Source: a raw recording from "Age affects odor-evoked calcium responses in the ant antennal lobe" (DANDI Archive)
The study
The authors image calcium in the antennal lobe of living clonal raider ants (Ooceraea biroi) to ask whether odour coding differs between young, nurse-like workers (about two weeks old) and older, forager-like workers (about two months old). Ants received five general odorants or two alarm pheromones at 3% or 48%, or the paraffin oil solvent.

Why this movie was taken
It is one of many single-trial recordings, not chosen for what it shows. A 61-day-old worker was given 3% 4-methyl-3-heptanol, an alarm pheromone, triggered from 2.4 to 7.4 s. GCaMP6s (brighter when calcium rises) is in Orco-positive olfactory sensory axons in the glomeruli. Two-photon, right antennal lobe; up is lateral, right anterior, though the picture may be rotated or mirrored. Top row: mean of 4 planes 25-70 µm deep; bottom: 85-130 µm. Left: fluorescence; right: change from the first 3 volumes (dark grey none, brighter a rise, black a fall). 40 volumes, 1.21 s apart, 0 to 47.18 s; 0.385 µm per pixel. Only 8 of 33 planes are used, so some glomeruli are missed. Planes are aligned in x and y only; depth shifts can cause flicker or mottling, and bleaching is uncorrected.

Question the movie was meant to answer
Does calcium in the antennal lobe change around the odour, and if so where, when and for how long?

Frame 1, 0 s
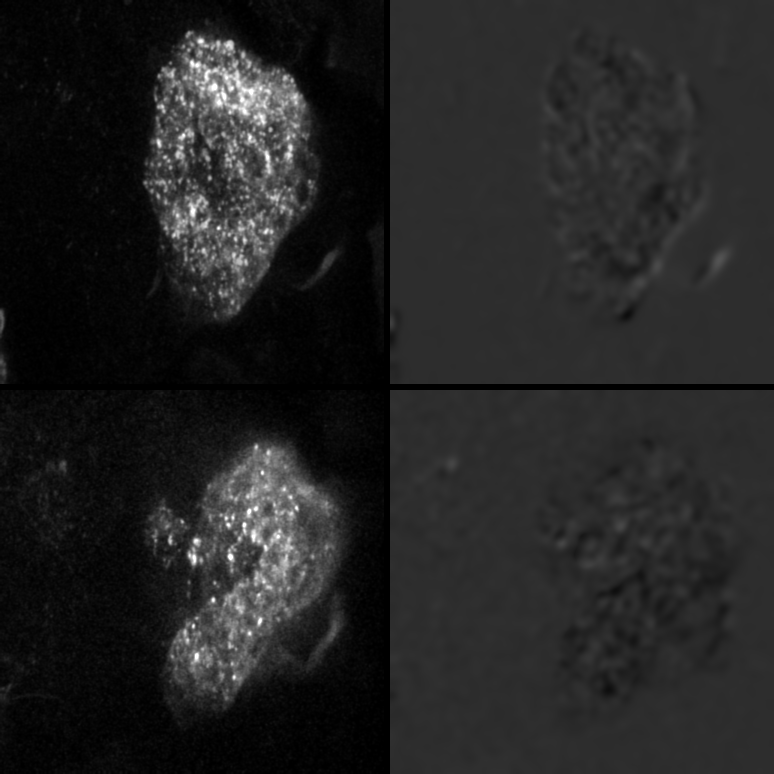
The antennal lobe is at rest, about 2.4 s before the alarm pheromone is triggered. Here the axons of Orco-positive olfactory neurons, whose cell bodies sit in the antenna, end in glomeruli. In insects generally, each neuron pairs Orco with one tuned odorant receptor to form an odour-gated cation channel, and axons sharing a receptor converge on the same glomerulus, where they contact projection neurons and local interneurons. Clonal raider ants have roughly 500 glomeruli. Spikes arriving from the antenna open presynaptic calcium channels, so GCaMP6s here reports the sensory input to each glomerulus rather than the output of the lobe.

The terminals already glow at resting calcium, filling a compact oval of neuropil in the shallow planes and a bent lobe with a small separate cluster deeper down. The dense bright puncta probably reflect uneven packing of sensor in axon swellings, not activity. No glomerulus-sized patch stands out from baseline; the paired light and dark edges along the lobe and the neighbouring strand fit slight tissue movement.

The experiment asks whether 4-methyl-3-heptanol, at a low dose in an older worker, recruits a few glomeruli or many, and how long their calcium stays raised.

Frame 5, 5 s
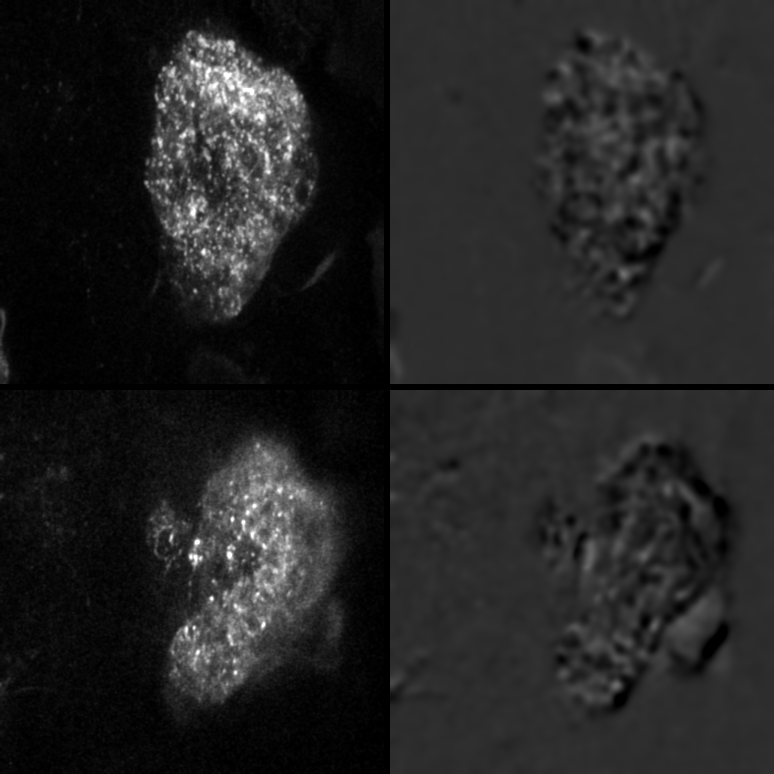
The antennal lobe shows no clear odour response yet; instead the brain itself shifts about 2.4 s after the trigger. At 5 s the deep neuropil is mottled throughout with adjoining rises and falls, and its outer border darkens. The neighbouring strand blurs and is replaced by a broad pale area with a dark rim outside the lobe, as expected if tissue moves through the imaging depth. Such movement could come from muscle contraction or haemolymph pumping, and one trial cannot tie it to the pheromone.

One candidate came before the large shift: in the first volume after the trigger, at about 3.6 s, a small crescent of terminals brightened at the lobe edge facing the deep cluster. It remains slightly raised now, but with a dark partner beside it, so displacement may contribute. A brief rise near the narrow end of the shallow lobe has not lasted. Nothing suggests lobe-wide recruitment; a real response would probably be confined to a few glomeruli and should outlast the movement.

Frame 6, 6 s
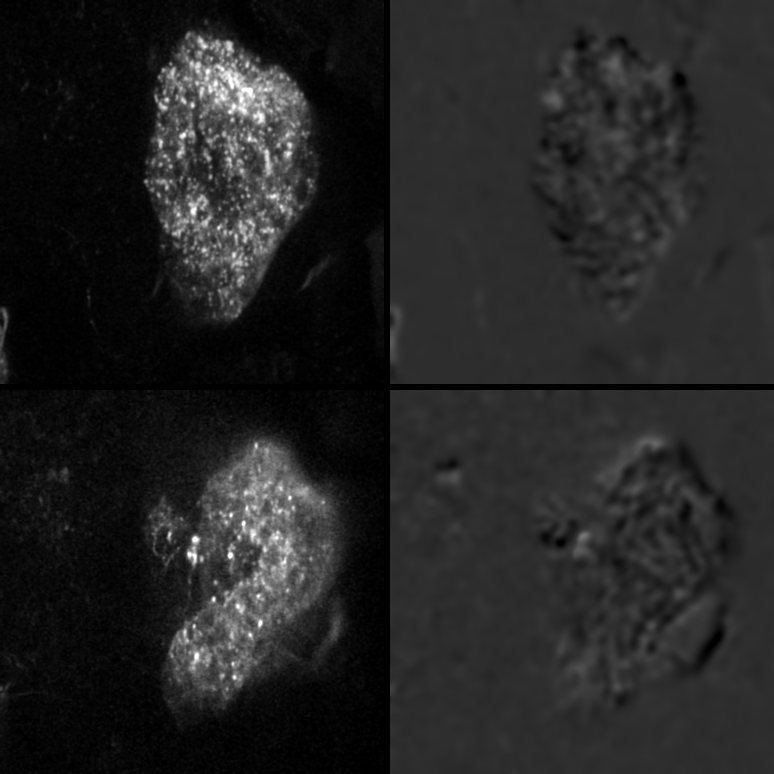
The brain is partly settling back while the odour valve is still triggered, and the small deep candidate now looks more like moving tissue than a sensory response. The mottling in the deep neuropil has weakened, the neighbouring strand has sharpened again and the pale area beside it is dimmer, although its dark rim shows that the tissue has not fully returned to its resting position.

The terminals at the lobe edge facing the deep cluster again form a raised patch, and their puncta look brighter. However, the exact spot that brightened by about a quarter at 3.6 s fell well below rest at 5 s before brightening again, while neighbouring terminals rose instead. Presynaptic calcium read through slow GCaMP6s should not switch sign from one volume to the next; a few very bright axon swellings shifting position would do so. The dark spots in the adjacent cluster and a paired dark and light spot far from the lobe show the same displacement.

The rest of the lobe shows no clear glomerulus-sized rise, so no receptor neurons can yet be said to respond, about 3.6 s after the trigger.

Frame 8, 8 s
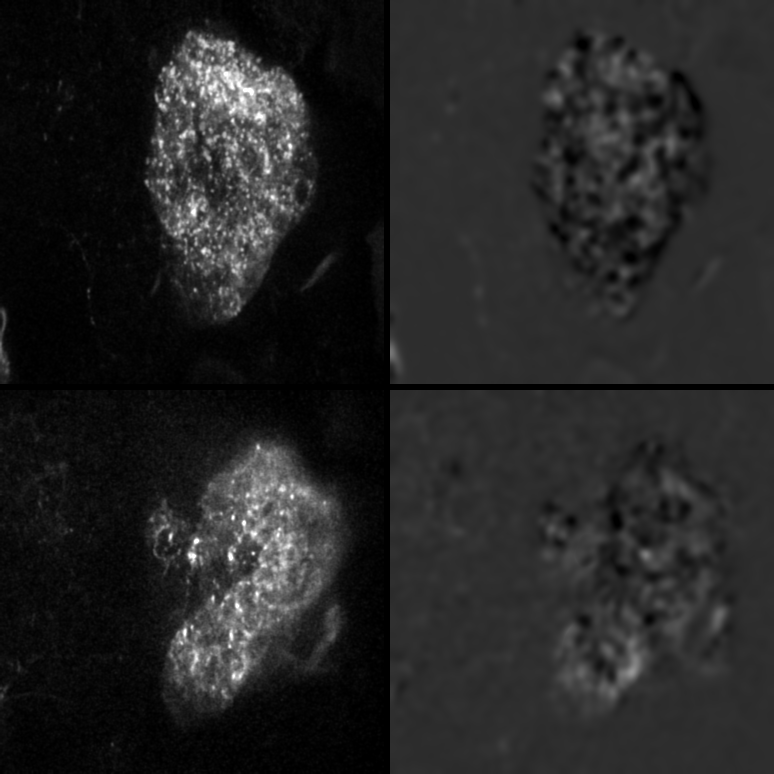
The far arm of the bent deep lobe gives the first hint of a response as the trigger ends, while the early candidate facing the small cluster has lost its compact patch. The far arm became patchily brighter at about 7 s. By 8 s, roughly a second after the trigger ended, it carries a raised border around a darker, mottled core. The border is brightest on the side facing the strand, where the terminals are about a third above rest, against roughly a tenth in the core.

That unevenness would fit receptor axons of one glomerulus starting to fire on top of a general shift. Odour that takes several seconds to reach the antenna, with slow GCaMP6s kinetics, could produce such a late start. However, the strand beside the lobe has swung from a dark rim to a bright streak, puncta in the far arm look drawn out, and the shallow lobe is more coarsely mottled. The brain is therefore still shifting, probably partly in depth, and calcium input here remains unproven unless the rise persists after it settles.

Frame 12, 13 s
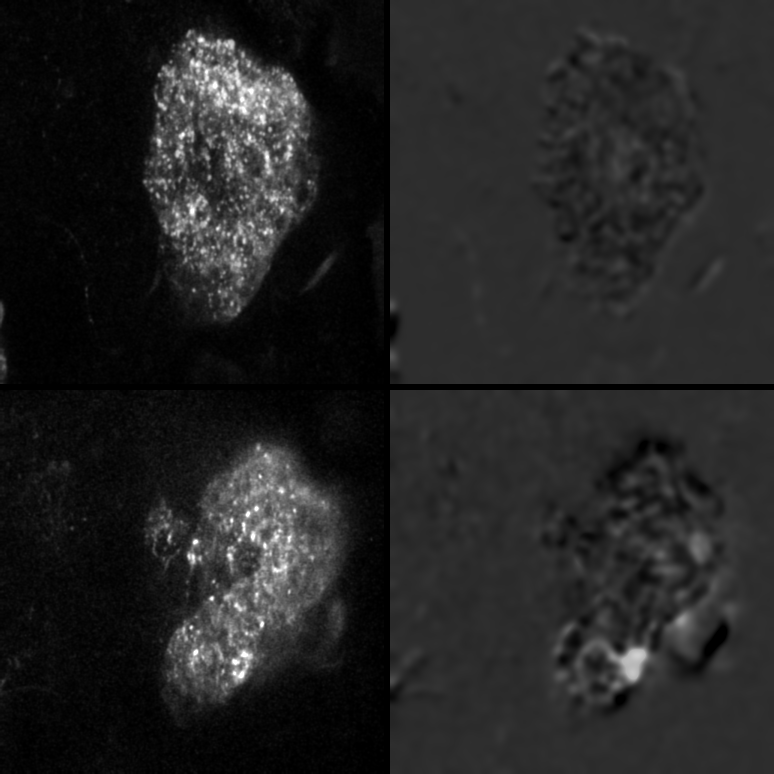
One small site in the deep lobe now behaves like a glomerulus receiving sensory input. On the far arm's edge facing the strand, axon terminals brightened as spots at 10 s, became a compact patch by 11 s and strengthened to nearly twice their resting brightness by 13 s, with bright puncta there in the fluorescence. Meanwhile the strand flipped between dark and bright, yet the patch kept its place and grew, which displacement alone explains poorly. The broader rise noted at 8 s mostly did not last; only this edge intensified.

A second, weaker rounded patch on the outer side of the main deep neuropil, about a third above rest, has held since 11 s, so probably two glomeruli are recruited. The shallow mottling has weakened, with no clear response there.

Calcium is still rising almost 6 s after the trigger ended. In another trial of this ant with the same pheromone, matching sites rise at 7-10 s, and another ant given it also shows two similarly placed deep rises at that time; this ant's propionic acid trial shows neither. Slow odour delivery followed by lingering pheromone therefore explains the timing better than spontaneous firing. The dark strand and fringe show that some movement persists.

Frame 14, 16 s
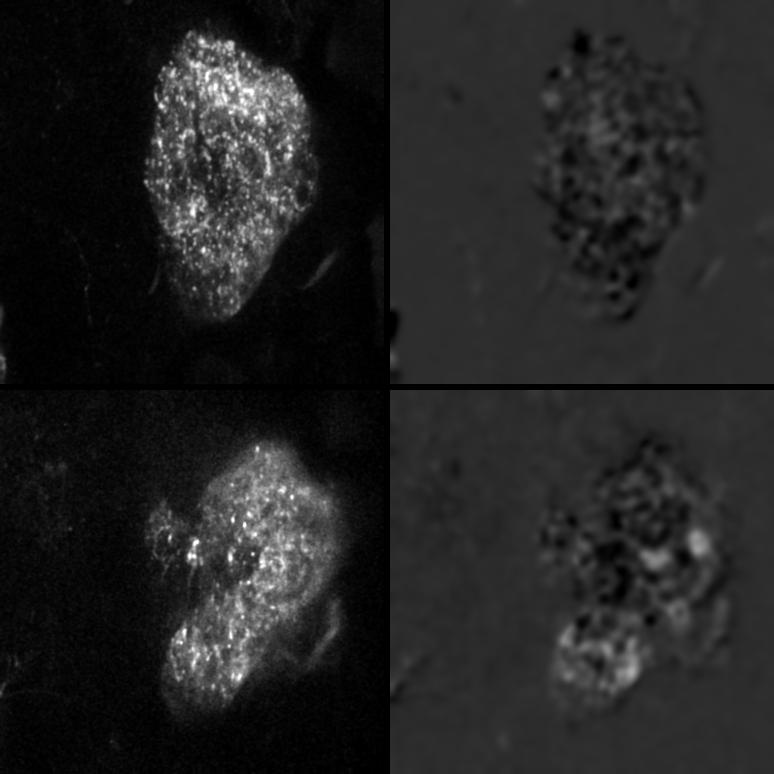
Two small deep sites keep a raised signal when the brain briefly settles, which strengthens the case for local sensory input. At 15 s the surrounding mottling nearly clears, yet terminals on the far arm's edge and in the weaker outer patch of the main neuropil stay bright in place. Continued receptor firing, or slow GCaMP6s decay after it, could explain this about 8 s after the trigger ended.

By 16 s the brain has probably shifted in depth again: the strand sharpens, the central neuropil darkens, and the edge patch blurs into a diffuse rise across the far arm. The edge terminals are still more than 40% above rest, down from about 80%, and a drop that fast during a shift need not mean their calcium fell. The 8 s spread across the whole arm accompanied a similar strand change, so it too was probably movement rather than broad recruitment.

The outer patch survives this shift and brightens, making it now the steadier candidate. A neighbouring patch further inside also strengthens from faint streaks, but needs to persist. The shallow lobe shows only coarser mottling.

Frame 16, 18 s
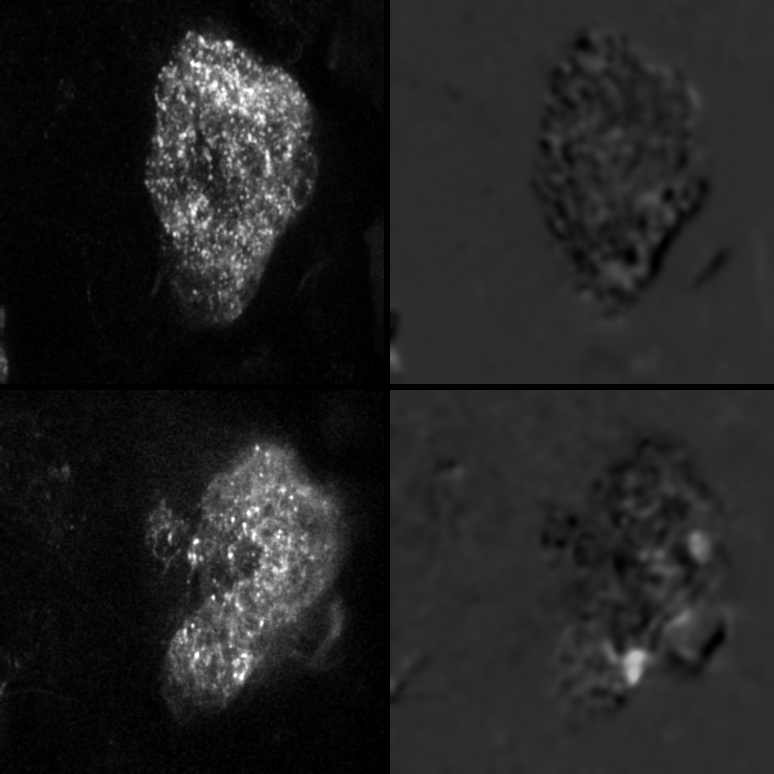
The edge glomerulus on the far arm still carries raised calcium, so its blurring at 16 s was probably the brain moving in depth rather than the sensory input stopping. At 17 s its terminals stand out again as a compact patch within the diffuse rise. By 18 s that rise has mostly gone while the patch is strong at the same site, about three quarters above rest, with bright puncta there in the fluorescence.

The outer patch of the main neuropil stays raised throughout, though slightly weaker. The inner neighbour seen at 16 s breaks into streaks and now looks like displacement.

Two sites raised almost 11 s after the trigger ended outlast what GCaMP6s decay alone would usually explain. Their receptor neurons are probably still firing, most likely to lingering pheromone. The strand is dark again, so tissue position may exaggerate the edge patch's recovery. The shallow lobe shows shifted borders but no comparable patch.

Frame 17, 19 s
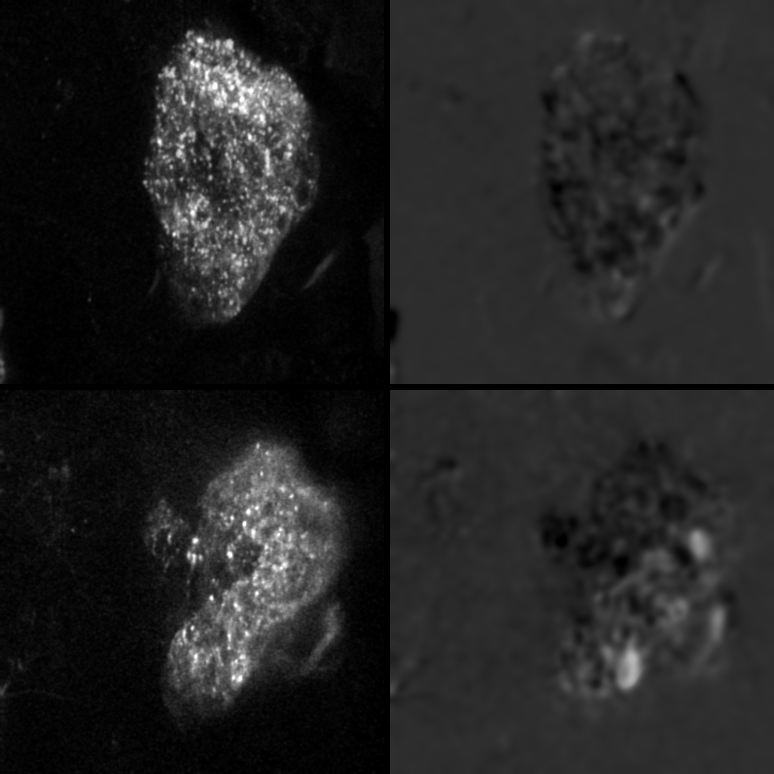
The two deep glomeruli keep their raised calcium while the brain shifts again, which makes sustained sensory input more convincing than it was at 18 s. The strand has swung from dark to bright, yet the terminals on the far arm's edge still form a compact patch at nearly the same place, now a smoother oval and slightly dimmer. At 16 s a bright strand coincided with blurring of this patch, so its clear outline now argues against tissue position alone producing it. The outer patch of the main neuropil stays at least as bright as before.

About 12 s after the trigger ended, receptor neurons feeding both sites are probably still firing, most likely driven by lingering pheromone.

Elsewhere, the small cluster and nearby neuropil darken while the strand-facing side gains diffuse, mottled rises. This opposed pattern fits tilt or depth movement better than newly recruited glomeruli. The shallow lobe shows no localised response.

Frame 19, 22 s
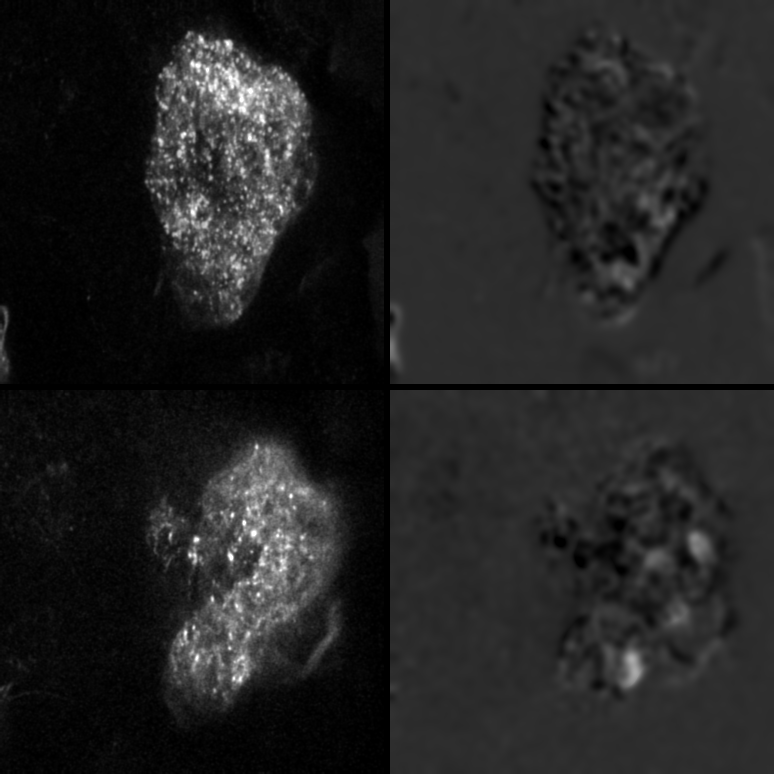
The two main candidate glomeruli still carry raised calcium about 14 s after the trigger ended, so their sensory axons are probably still receiving spikes. The outer patch of the main neuropil dips slightly at 21 s and recovers by 22 s without changing place. The far arm's edge patch brightens into an angular shape at 21 s, then becomes a narrower, dimmer crescent. Because the strand's rise also fades and its surroundings shift, that change probably reflects movement of the terminals rather than a burst and decline in firing.

Two weaker patches now stand out as the strand-facing mottling clears: one inward of the outer patch, the other nearer the strand. The inner one, which the 18 s note read as displacement, may deserve reconsideration because it has returned near the same place, though it nearly disappeared at 21 s. The shallow lobe's paired light and dark borders still fit displacement, with no convincing local rise.

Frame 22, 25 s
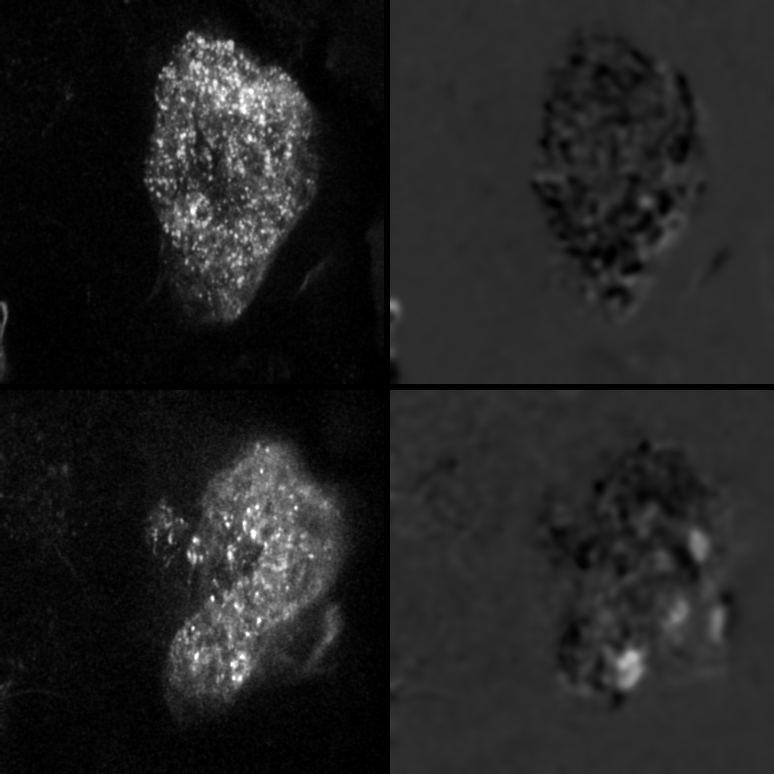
The two main candidate glomeruli hold raised calcium through another large brain shift, about 18 s after the trigger ended, so sustained firing of their sensory axons becomes harder to dismiss. At 24 s the strand darkens beside a broad pale area, much as in the 5 s disturbance, when neither patch was noted. This time the far arm's edge patch stays bright and compact, while the outer patch dims but keeps its place and recovers by 25 s. A similar displacement without these patches early on suggests their calcium changed in between, although the position may not match exactly.

The weaker patch nearer the strand merges into the pale area at 24 s and returns at 25 s, making it a possible third site. The inner patch has faded to a faint smudge, so the 22 s suggestion to reconsider it gains little support. The shallow lobe darkens in coarse spots, probably through depth movement or bleaching, and shows no local response.

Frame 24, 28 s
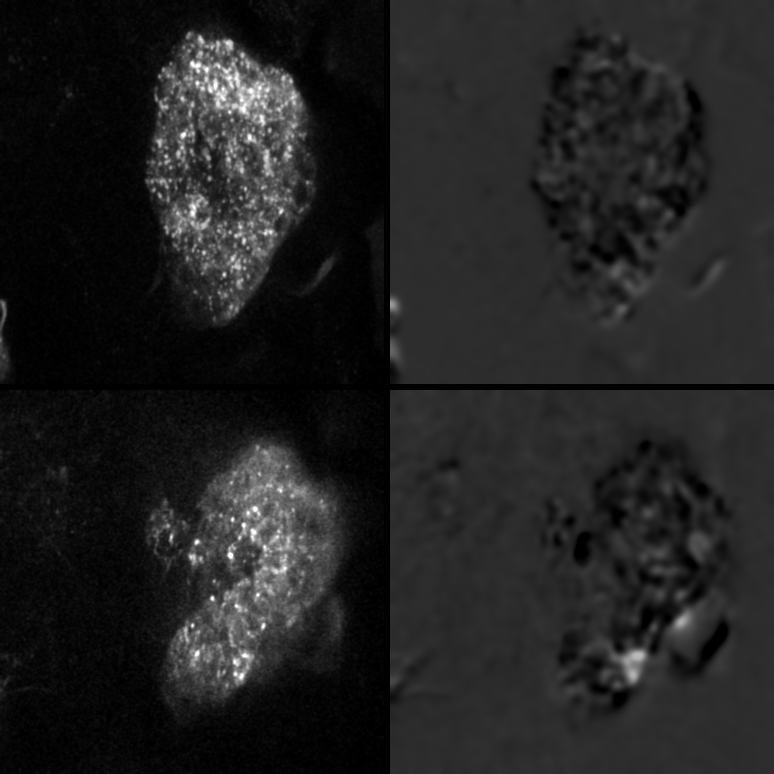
The edge glomerulus on the far arm keeps a raised calcium signal about 20 s after the trigger ended, while the outer glomerulus may be starting to lose its own. The edge patch is rounded at 27 s, then becomes angular at 28 s as the brain shifts again: the deep strand gives way to a dark band beside a pale area, as at 24 s. Its receptor axons are probably still receiving spikes, since it has stayed bright across several tissue positions, but the shape change looks mechanical.

The outer patch weakens in both volumes without leaving its place. Falling receptor firing could cause this, but it also dimmed in the 24 s shift and then recovered, so the trend needs a settled brain to be trusted.

The possible third site breaks into streaks, then is replaced by a bright wedge against the pale area. It follows the strand's movement too closely to count as sensory input, which weakens the 25 s suggestion. The shallow lobe again shows only mottling.

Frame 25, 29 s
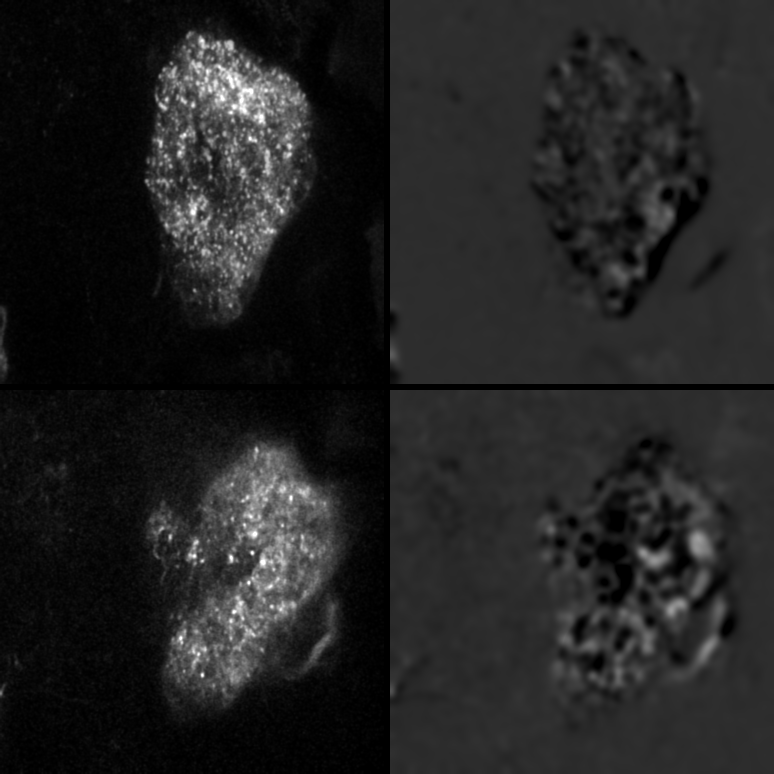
The outer glomerulus of the main deep neuropil still has raised calcium about 22 s after the trigger ended, so the weakening at 28 s was probably movement, not its receptor axons falling silent. Its patch is now compact and much brighter at the same site. A jump that large within one volume, as the whole lobe shifts, need not mean a new burst of firing.

The brain seems to have returned to a position like that at 16 s: the strand is sharp and bright, the central neuropil dark, and the far arm diffusely mottled. The edge glomerulus again loses its compact patch, this time dropping from about 60% above rest to its resting brightness, further than at 16 s. Its terminals have probably left the sampled depth, since GCaMP6s would not usually decay that completely within about a second, but a real fall in calcium can only be excluded if it returns.

The inner patch also reappears as a curved streak, as at 16 s, which suggests it depends on tissue position. The shallow lobe's dark strand-facing border, with mottling beside it, fits the same shift.

